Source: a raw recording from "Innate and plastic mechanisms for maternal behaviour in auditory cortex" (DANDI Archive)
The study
The authors image calcium in excitatory or inhibitory neurons of the auditory cortex of female mice while playing tones, pup distress calls and altered calls. They ask how much of the cortex's sensitivity to pup calls is innate, and how experience with pups and oxytocin shape it.

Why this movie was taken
It is one of many recordings from virgin females co-housed with a mother and litter and tested for pup retrieval every 12 hours, so that the same animal can be compared at successive stages. This C57BL/6 female was still classed as naive, 24 h before her first retrieval. One grey panel shows in vivo two-photon imaging of a calcium indicator (not named) in excitatory neurons; a cell brightens as calcium rises with firing. Pitch-shifted versions of a pup call were played, but sound times are not stored, so no change can be tied to a particular call. The clip is an excerpt (raw frames 652-885 of 980), 0 to 59.14 s, 232 frames at about 3.9 per second. Each frame is a running mean of 3 frames (0.8 s), lightly smoothed, with fixed contrast. Motion and bleaching are not corrected. Scale is not recorded; the picture may be rotated or mirrored. Nobody chose it for its content, so it may be uneventful.

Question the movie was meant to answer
Do excitatory neurons in the auditory cortex of a still-naive co-housed virgin change their calcium signal while pitch-shifted pup calls are played, and if so, which cells and when?

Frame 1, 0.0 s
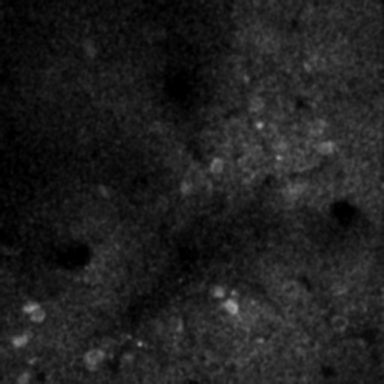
Excitatory neurons of the auditory cortex, which are pyramidal cells in most layers, receive thalamic input and dense recurrent input, under the control of local inhibition. Spikes open voltage-gated calcium channels, and calcium binding brightens the indicator in the soma; it fades over hundreds of milliseconds to seconds as calcium is pumped out and the indicator unbinds. In other auditory cortex work, sounds usually drive only a small fraction of these cells, often unreliably. Here pitch-shifted pup calls probe how broadly a naive co-housed virgin's neurons accept variants of the call, before she first retrieves.

At the start the population looks mostly quiet: a few dozen somata stand out from a dim haze of labelled dendrites and axons. Several are rings with darker centres, as expected when the indicator is kept out of the nucleus. A few compact cells, including a close pair and neighbouring somata in the close-up, are much brighter; they may be firing, but strong expression or a filled nucleus would look the same in one frame. The sharp dark holes are probably blood vessels crossing the plane, and the broad dim zones probably lie under surface vessels or express less indicator, so silence there is hard to judge.

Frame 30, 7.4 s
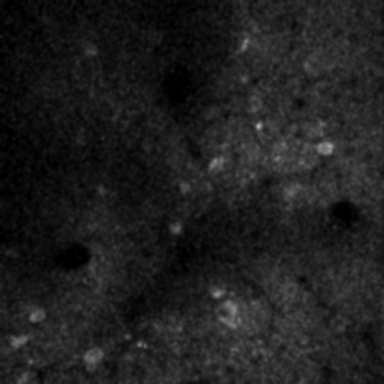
Single neurons are firing in turn, at different times, rather than the population responding together. One of the close pair of somata and the brightest soma in the other bright group fade within the first few seconds while nearby cells persist, so they were probably decaying from earlier firing, not just strongly labelled. A soma cut by the border of the imaged field peaks near 1.5 s, and a distant, isolated one in the dim zone near 2.0 s; both fade by half within about a second, as expected after a brief burst. Another, beside the dark band, peaks near 3.3 s, falls, and peaks again near 6.7 s, so it fires twice. A compact soma at the top of the group that had dimmed bursts at 6.9 s, while the two cells below it change less.

At 6.1 s a short branched process lights up without a visible soma, then dims with a bright spot on the edge of a soma in the active group flashing at the same moment. The process is probably a dendrite carrying back-propagating spikes or local synaptic calcium, though an axon is possible. Such sparse, staggered activity could be call-driven or spontaneous.

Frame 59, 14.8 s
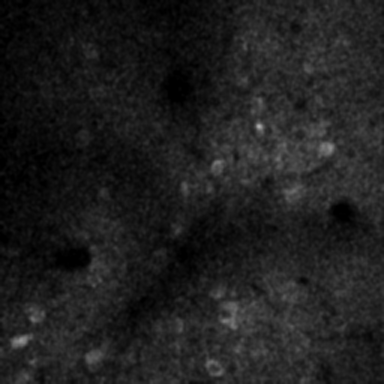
One neuron in the lower group now fires the strongest event so far: calcium in a wedge-shaped body climbs in steps from about 5 s, peaks near 11-12 s and has fallen by about two-thirds by 14.8 s, though not yet to its level in the first seconds. Steps on the way up point to repeated bursts, each adding calcium before the last is cleared. The arc-shaped cell above it stays dim throughout, and the compact soma at the top of the group fades, as does the soma beside the dark band, so even close neighbours fire independently.

The bright oval soma in the opposite group also rises to a peak near 11.5 s, and a soma-sized body farther out flares alone at 10.8 s and is gone two seconds later. This overlap could reflect shared drive, but most cells do not join. Pinpoint flashes at 11.3 and 13.6 s are probably calcium in dendrites or axons crossing the plane. At 14.8 s a ring-shaped soma with a dark nucleus emerges below the group, probably newly active.

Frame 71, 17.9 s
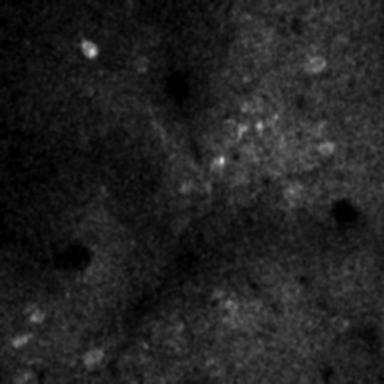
Two neurons fire strongly one after the other, and then several structures brighten together. The ring-shaped soma brightens sharply to a peak at 15.4 s while its neighbours barely change, so it was firing; focus alone would not explain its emergence. Its calcium falls by 16.4 s and it is nearly lost by 17.4 s. The isolated soma in the dim zone, which fired near 2 s, climbs again from 16.4 s, peaks near 16.9 s with a short stub of dendrite, and is still bright at 17.9 s, probably after a longer burst. So dim regions do contain responsive cells.

By 17.4 s the bright spot at the edge of a soma in the active group flashes as it did at 6.1 s, perhaps calcium in an adjoining cell or dendrite. At 17.9 s a ring-like soma farther off is already half-way up its rise, and a faint soma beside the isolated one, a long thin process and several puncta begin to join it. Shared input, possibly a call, would recruit such scattered structures together. Steadily labelled somata keep their brightness, so a change of focus is a poor explanation for most of it.

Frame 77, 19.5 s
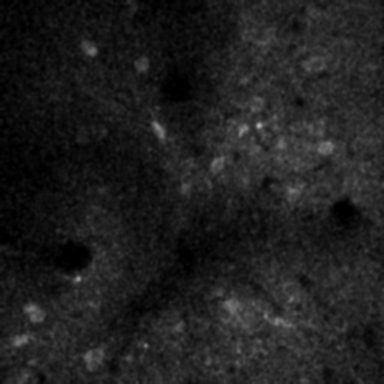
A scattered set of neurons and processes has fired almost together, the first clear joint event. The ring-like soma rises first, near 17.7 s; the faint neighbour of the isolated soma, a small angular body and a smaller one above it in the active group, and a spindle-shaped body follow by 18.2 s. The dim haze of dendrites and axons between them brightens too, peaking at 18.4 s, as expected when many fine processes carry calcium at once. Such a volley points to shared input, possibly a call, although arousal or a small movement could also recruit scattered cells. Most somata still do not join.

The members then part company as each clears its calcium. The angular body peaks near 18.4 s and has lost more than half its rise by 19.5 s, with a decay time near one second, whereas the spindle stays high until about 19.5 s and the punctum beside the angular body never changes. The long thin process leads into the spindle, so it was probably that neuron's dendrite, although the spindle could be a thick dendritic segment. A punctum with a short tail flashes beside a vessel at 18.9-19.2 s, and a beaded process lights up elsewhere by 19.5 s; these are probably local events in dendrites or axons. The isolated soma decays from its own earlier burst.

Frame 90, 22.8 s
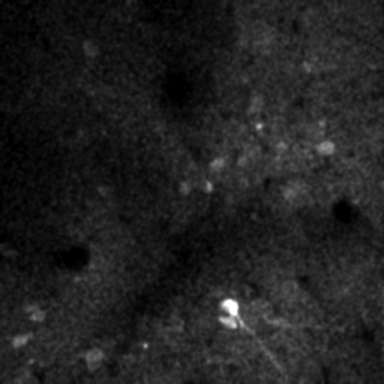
The lower pair of neurons now produces the brightest event so far. The wedge-shaped cell fires first, with a modest rise that peaks near 20.5 s and partly decays by 21.0 s. Its upper neighbour, quiet during the wedge's earlier burst, then goes from dim to very bright between 22.3 and 22.8 s, and the wedge brightens again with it. So abrupt a rise, despite averaging, points to a high-frequency burst. A long thin process lights up at the same time, thicker near the somata, so it is probably a dendrite carrying back-propagating spikes; which cell owns it is unclear. The pair may share input or be connected, but light spilling from the brighter cell could add to the wedge's signal.

Elsewhere, a small compact body beside the active group peaks near 22.3 s and is already fading at 22.8 s. The spindle and the isolated soma fade gradually, as calcium left by their earlier firing is cleared. Most cells do not join the burst, so any call-driven response here is sparse.

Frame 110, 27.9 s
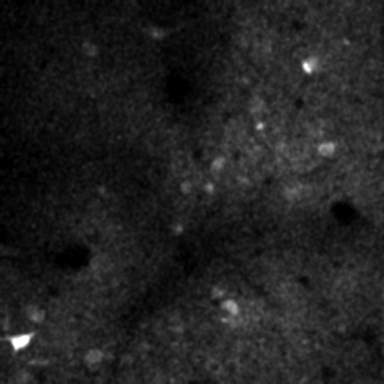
The lower group fires again together, and then widely separated cells switch on. The upper cell stays very bright to about 24 s and then decays over about two seconds; the wedge drops well before it, by 24 s, so its rise was its own firing and not just spilled light. The long process is continuous with the upper cell's tapering base, so the dendrite left uncertain earlier probably belongs to this cell. It dims sooner than the soma, as expected of a thin process with a high surface-to-volume ratio, which clears calcium quickly. Near 26 s the wedge fires again, the upper cell rises modestly with it, and a third soma just above follows at 26.9 s, so the three probably share some excitation. The compact body in the active group also peaks near 25.9 s.

Between 27.4 and 27.9 s, a soma near the border of the imaged field, moderately bright until now, becomes intensely bright with short processes at its corners, as in a pyramidal cell. A distant soma across the field and one beside the dark band flare by 27.9 s, and fainter bodies join. Shared input, perhaps a call, is plausible, but coincident spontaneous firing remains possible. Vessel outlines change little, so focus drift is unlikely to explain the two strong events.

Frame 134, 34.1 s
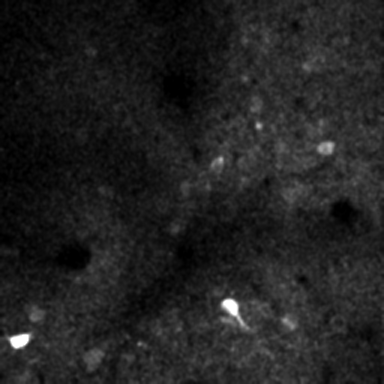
The scattered set that fired together at 18.4 s fires together again at 28.4-28.9 s: the spindle and its dendrite, the faint soma beside the isolated one, and the angular bodies of the active group all rise within about half a second, and the haze between them brightens. The same members returning about 10.5 s later is hard to ascribe to chance and points to a shared input that they all receive, possibly a call.

Two other neurons dominate afterwards with different patterns. The edge soma stays intensely bright for over six seconds, longer than any earlier cell. Its core saturates the display, but its unsaturated rim and corner processes peak near 28.3, 30.0 and 33.3 s, so it probably fires repeated bursts and is not simply clearing one large calcium load. The distant soma that flared with it fades by about 32 s, so their firing did not stay matched. The upper cell of the lower pair fires modestly near 30.0 s, settles, then bursts strongly by 34.1 s. Its process brightens with the soma both times, strengthening the case that it is this cell's dendrite. The wedge fires a separate brief burst at 32.5 s and stays dim during the larger one, so the two cells need not fire together. A soma beyond the pair peaks near 31.5 s and fades.

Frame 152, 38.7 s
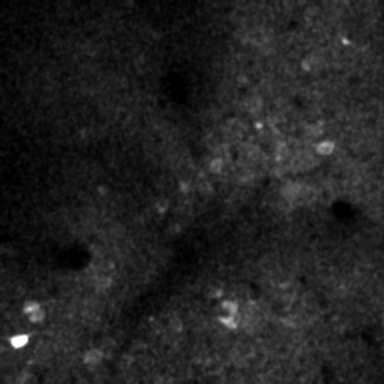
Activity in the lower pair passes from one neuron to the other. The upper cell's calcium falls over about three seconds after its burst, and its dendrite is lost by 37.1 s. The wedge, barely visible at 36.4 s, is bright by 37.1 s and largely faded by 38.7 s, while its neighbour keeps dimming. Spilled light therefore cannot explain the wedge's rise. In their first joint event the wedge led, so the order is not fixed, which argues against one cell simply driving the other.

The edge soma has now stayed intensely bright for over ten seconds. Its rim brightens once more near 36.2 s and then begins a slow decline from about 37 s, so firing probably continued until then, although abnormal calcium handling remains possible. Between 38.4 and 38.7 s a soma close to it brightens beside a steadier neighbour, and a faint ring-like soma near the dark band and the third soma of the lower group begin to rise with it, probably the start of another joint event.

In the opposite part of the field, the distant soma that flared at 28 s peaks briefly near 36.4 s, and a punctum flashes at 38.7 s, probably in a dendrite or axon.

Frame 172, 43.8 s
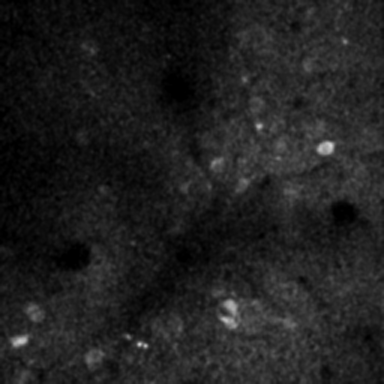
A third joint event passes through the tissue, with a partly different cast. Between 38.7 and 39.7 s the haze between the cells brightens more than at any earlier time; a soma near a vessel, two bordering the dark band and puncta and short processes in the active group light up, and a few members of the earlier set, the upper angular body and the faint soma beside the isolated one, return weakly. It peaks near 39.2 s, about ten seconds after the last. That spacing again suggests a recurring input, possibly calls, with different calls perhaps favouring different cells. The dark-band soma and most puncta fade by 40.5 s, but the vessel-side soma decays until about 42 s, so the shared input left different calcium loads.

The edge soma finally winds down after more than 13 s. Its core is still intense at 41.2 s and much dimmer by 43.0 s, but its unsaturated rim has been falling steadily since about 37 s, a decline of some six seconds that favours firing that stopped or slowed, followed by ordinary clearance of a large load.

By 42.0 s the wedge bursts again, its neighbour rising only slightly, as the oval cell of the active group brightens and stays high. At 43.8 s three aligned puncta appear without a soma, probably boutons along an axon or swellings on a thin dendrite.

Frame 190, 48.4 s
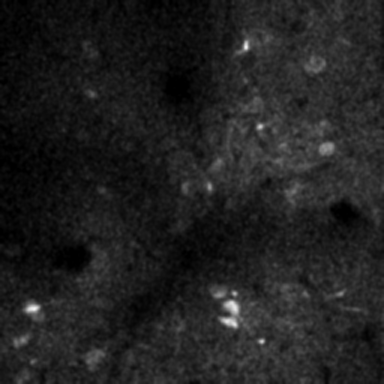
Neighbouring neurons in the lower group fire in changing combinations, then all together. As the wedge's calcium falls, an elongated soma beyond the pair peaks near 45.3 s, and the upper cell rises at the same moment, so this time the upper cell pairs with a different partner; the elongated soma is largely faded by 46.9 s. By 47.6 s the wedge and its upper neighbour have brightened, the third soma just above follows by 48.1 s, and the upper cell's dendrite reappears faintly. Brief shared excitation, possibly a call, could recruit all three; the third cell's separate outline makes spilled light a poor explanation for its rise. A punctum beside it flashes at 44.5 s, while that soma is dim, and again at 48.4 s, so it is probably a different cell's process.

Farther away, the short branched process that lit up at 6.1 s does so again from 46.9 s, still with no obvious soma, so the same dendrite has been re-excited. The soma beside the edge cell, active at 38.7 s, brightens strongly by 48.1 s, while the oval cell slowly clears its calcium. By 48.4 s the compact body of the active group flashes, and the ring-like soma that led the 18.4 s volley begins to rise with several thin processes, as it did then.

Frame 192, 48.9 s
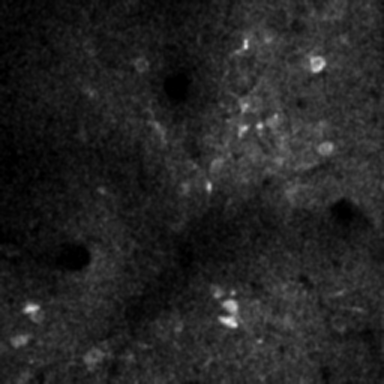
The scattered set now fires together for the third time in strength. The ring-like soma again leads, becoming much brighter within half a second around a still-dark nucleus; the two angular bodies of the active group, the faint soma across the vessel and the spindle with its dendrite follow by 48.9 s, and the haze between them brightens. Joint events have now come near 18.4, 28.9, 39.2 and 49 s, about ten seconds apart, with the ring-like soma ahead of the angular bodies in the first and in this one. A regular return of the same cells in a similar order is what a repeated external stimulus would produce, and calls are the obvious candidate, though their times are unknown. A movement or arousal response to a sound could also recruit cells.

The oval cell dims and turns ring-like at the same time, so a small shift of the plane is probably mixed in. It cannot account for the event, because steady somata keep their brightness and the members rise in sequence.

In the lower group, the third soma and the distant punctum fade while the wedge and upper cell stay bright, so the trio's shared event left different calcium loads. The branched process stays lit, probably from continuing dendritic calcium entry.

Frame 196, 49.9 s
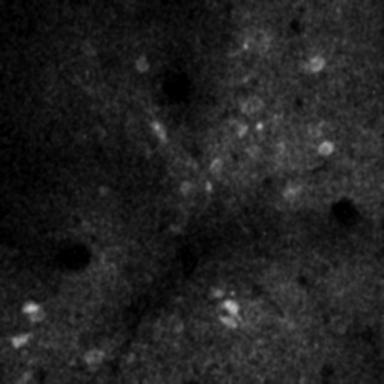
The joint response is now dying away, each member clearing calcium at its own pace. The ring-like soma and the angular bodies peak near 49.2 s and decay with time constants of roughly 0.9-1.5 s, the faint soma and the spindle peak slightly later, near 49.5 s, and the spindle is still bright at 49.9 s. These staggered peaks and smooth decays are what indicator calcium does after firing.

A small movement of the plane is superimposed. The ring-like soma's dark nucleus partly fills in by 49.4 s, which an indicator kept out of the nucleus would not do, and the oval cell turns from ring-like to solid again by 49.9 s. The oval cell recovers while the joint members are still fading, so the movement and the calcium response have different time courses. The movement could be the animal's own reaction to a sound, but nothing here shows that.

The branched process fades, but the steadily labelled punctum in the active group persists. In the lower pair, the wedge dims sharply while its upper neighbour falls less, so their calcium probably diverges again.

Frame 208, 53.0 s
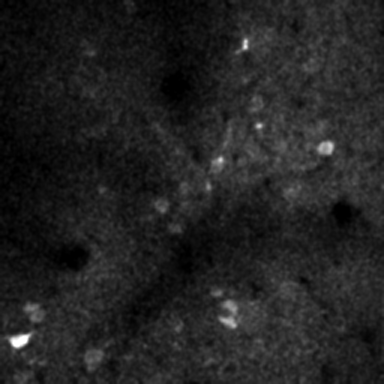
Widely separated neurons switch on within about half a second at the end of this interval, after a separate burst in the lower pair. The wedge recovers from its dip, peaks near 52.0 s and falls by 53.0 s, while its upper neighbour declines throughout, so they again carry different activity. The edge soma has one small, brief event near 50.4 s.

At 53.0 s the edge soma surges from moderate to intense, showing its corner processes; it is the cell that stayed bright for over 13 s earlier, now bursting again. Its close neighbour is meanwhile clearing calcium. In the active group, the spot on the side of a soma that flashed at 6.1 and 17.7 s lights up again, now with a thin process leading away, so it is probably a dendrite or a small adjoining cell. The short branched process strengthens for a third time from 52.5 s without a visible soma. A faint ring near the dark band brightens too; the same ring rose at 38.7 s, so it is probably a cell firing and not a change of focus.

This cluster comes about four seconds after the last joint event and involves other cells, so it does not fit the ten-second rhythm. Shared input or chance overlap could both explain it. The spindle across the vessel and its neighbouring soma fade gradually.

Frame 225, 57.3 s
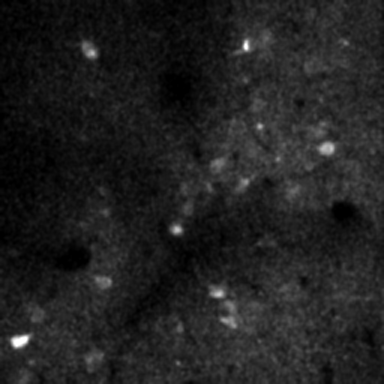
Neurons on both sides of the dark band fire in repeated, staggered bursts. The wedge dips, surges by 54.5 s, partly decays, rises again at 55.8 s and is dim by 57.3 s; this looks like separate bursts, each adding calcium before the last has cleared. Its upper neighbour changes much less. The compact soma bordering the dark band also rises twice, by 53.8 s and again from 55.8 s, but out of step with the wedge's first surge.

A recruitment sequence follows: a soma in the active group peaks near 56.6 s, the isolated soma in the dim zone climbs from 56.6 to 57.1 s, and the third soma above the pair and the vessel-side soma of 39.4 s switch on by 57.3 s. Shared input could recruit some of them, but the staggered onsets fit independent firing equally well, and this is about two seconds before the ten-second rhythm would bring the next joint event.

The edge soma's core stays intense, while its unsaturated rim peaks near 53.5 s and again near 56 s, consistent with repeated bursts. The branched process fades and then recovers without a visible soma, probably from renewed dendritic calcium. The faint ring near the dark band has lost its signal by 54.5 s, as its calcium is cleared.

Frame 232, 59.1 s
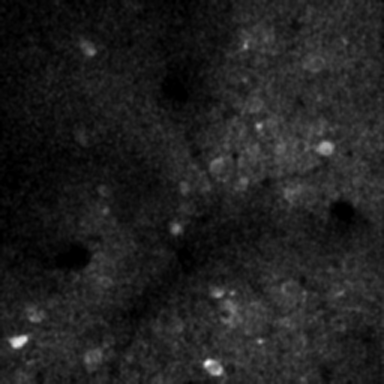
One neuron fires a strong, nearly solitary burst while the cells recruited just before it wind down. A ring-shaped soma below the lower group is faint at 57.6 s, peaks near 58.4 s and has begun to dim at 59.1 s. It is probably the cell that fired near 15.4 s, and brighter now than then. The vessel-side soma loses about two-thirds of its signal within a second, whereas the isolated soma, the dark-band soma and the third soma decline more slowly, probably from larger calcium loads or continued firing. The branched process dims. The edge soma leaves its saturated level near 57.6 s and is clearly dimmer by 58.2 s, so its second bout is ending after about four and a half seconds, much shorter than the first.

The clip stops just as the next joint event would be due, so whether it came cannot be seen. Across the clip, these naive excitatory neurons change calcium in two ways: sparse bursts in single cells, mostly out of step, and a scattered set that fires together near 18.4, 28.9 and 49.2 s, with a partly different set near 39.2 s. The ten-second spacing makes an outside stimulus likely for the joint events, but without sound times no call can be named.

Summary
Excitatory cortical neurons admit calcium when they spike, and the indicator brightens until that calcium is cleared. Two kinds of activity overlap here. Single neurons fired sparse, staggered bursts: a wedge-shaped cell peaked near 11-12 s, a ring-shaped soma at 15.4 and 58.4 s, an isolated soma at 2.0, 16.9 and 57.1 s, and the wedge's upper neighbour at 22.8 s and 34.1 s, when its probable dendrite also lit up. The edge soma stayed intense from about 27.9 to 41.2 s and surged again from 53.0 s, dimming from about 57.6 s; its unsaturated rim rose and fell several times, so it probably fired repeated bursts. A trio in the lower group brightened together near 26 and 47.6-48.1 s. In addition, a scattered set (a ring-like soma, a faint soma, a spindle with its dendrite and small angular bodies) fired together near 18.4, 28.9 and 49.2 s, and a partly different set near 39.2 s, each time as the haze of fine processes brightened. Small plane movements accompany some of these events but do not explain them. Most cells showed no clear event.

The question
Yes for calcium changes, and probably for a response to sound, but no call can be named. Single cells change clearly: the wedge and upper cell (22.8, 38.7, 48.9 s), the edge soma (38.7 s, against 19.5 and 48.9 s), the isolated soma (2.0, 16.9, 57.1 s) and the ring-shaped soma (15.4, 58.4 s). The best candidates for call-driven activity are the joint events at 18.4, 28.9, 39.2 and 49.2 s. They are about 40 imaging frames (10.2 s) apart, and field-wide brightening falls at the same place in a 40-frame cycle counted from the start of recording in two other pitch-shift recordings of the same length range, one from this mouse and one from another naive female. Timing that matches across recordings and animals points to a scheduled stimulus. No clear event came at the earlier point, near 8.2 s, so the response may depend on the variant or fail on some trials. Against this, a longer pitch-shift recording and two tempo recordings showed no clear 40-frame cycle, and small sound-triggered movements can themselves drive cortical activity, as shown in visual cortex (PMC9905016). The coincidences near 26, 48, 53 and 57 s fall off the cycle or ahead of it and could be spontaneous. The movie cannot show tuning to pitch or an effect of experience.

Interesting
1. A scattered set of cells fires together about every ten seconds, and the ring-like soma leads the angular bodies by roughly 0.3-0.5 s at 18.4 and 49.2 s. They may be the cells most excited by the calls in this field. Confidence is moderate: the rhythm is firm, but the sound schedule is inferred. Aligning the whole session to the sound log, with movement tracking and a calcium-independent marker for focus, would test it.

2. The edge soma stays bright for over 13 s with several peaks, then declines over about six seconds. It may fire persistent bursts, or handle calcium abnormally. In other auditory cortex work, prolonged burst firing to a trained sound appeared in about 5% of superficial neurons and was largely absent in untrained mice (PMC7459331), so such a cell in a naive animal is worth checking. Its first onset comes slightly before the joint event and its second is off the cycle, so it is probably not simply call-driven. Targeted cell-attached recording with unsaturated imaging would test it.

3. The wedge and upper cell sometimes brighten together (22.8, 26.1, 47.6 s) and sometimes separately (34.1, 38.7 s), in no fixed order, and the upper cell also rose with another neighbour at 45 s. They may share some input without one driving the other. I am fairly sure of the separation but not of its cause. Paired recordings, and source separation to remove spilled light, would test it.

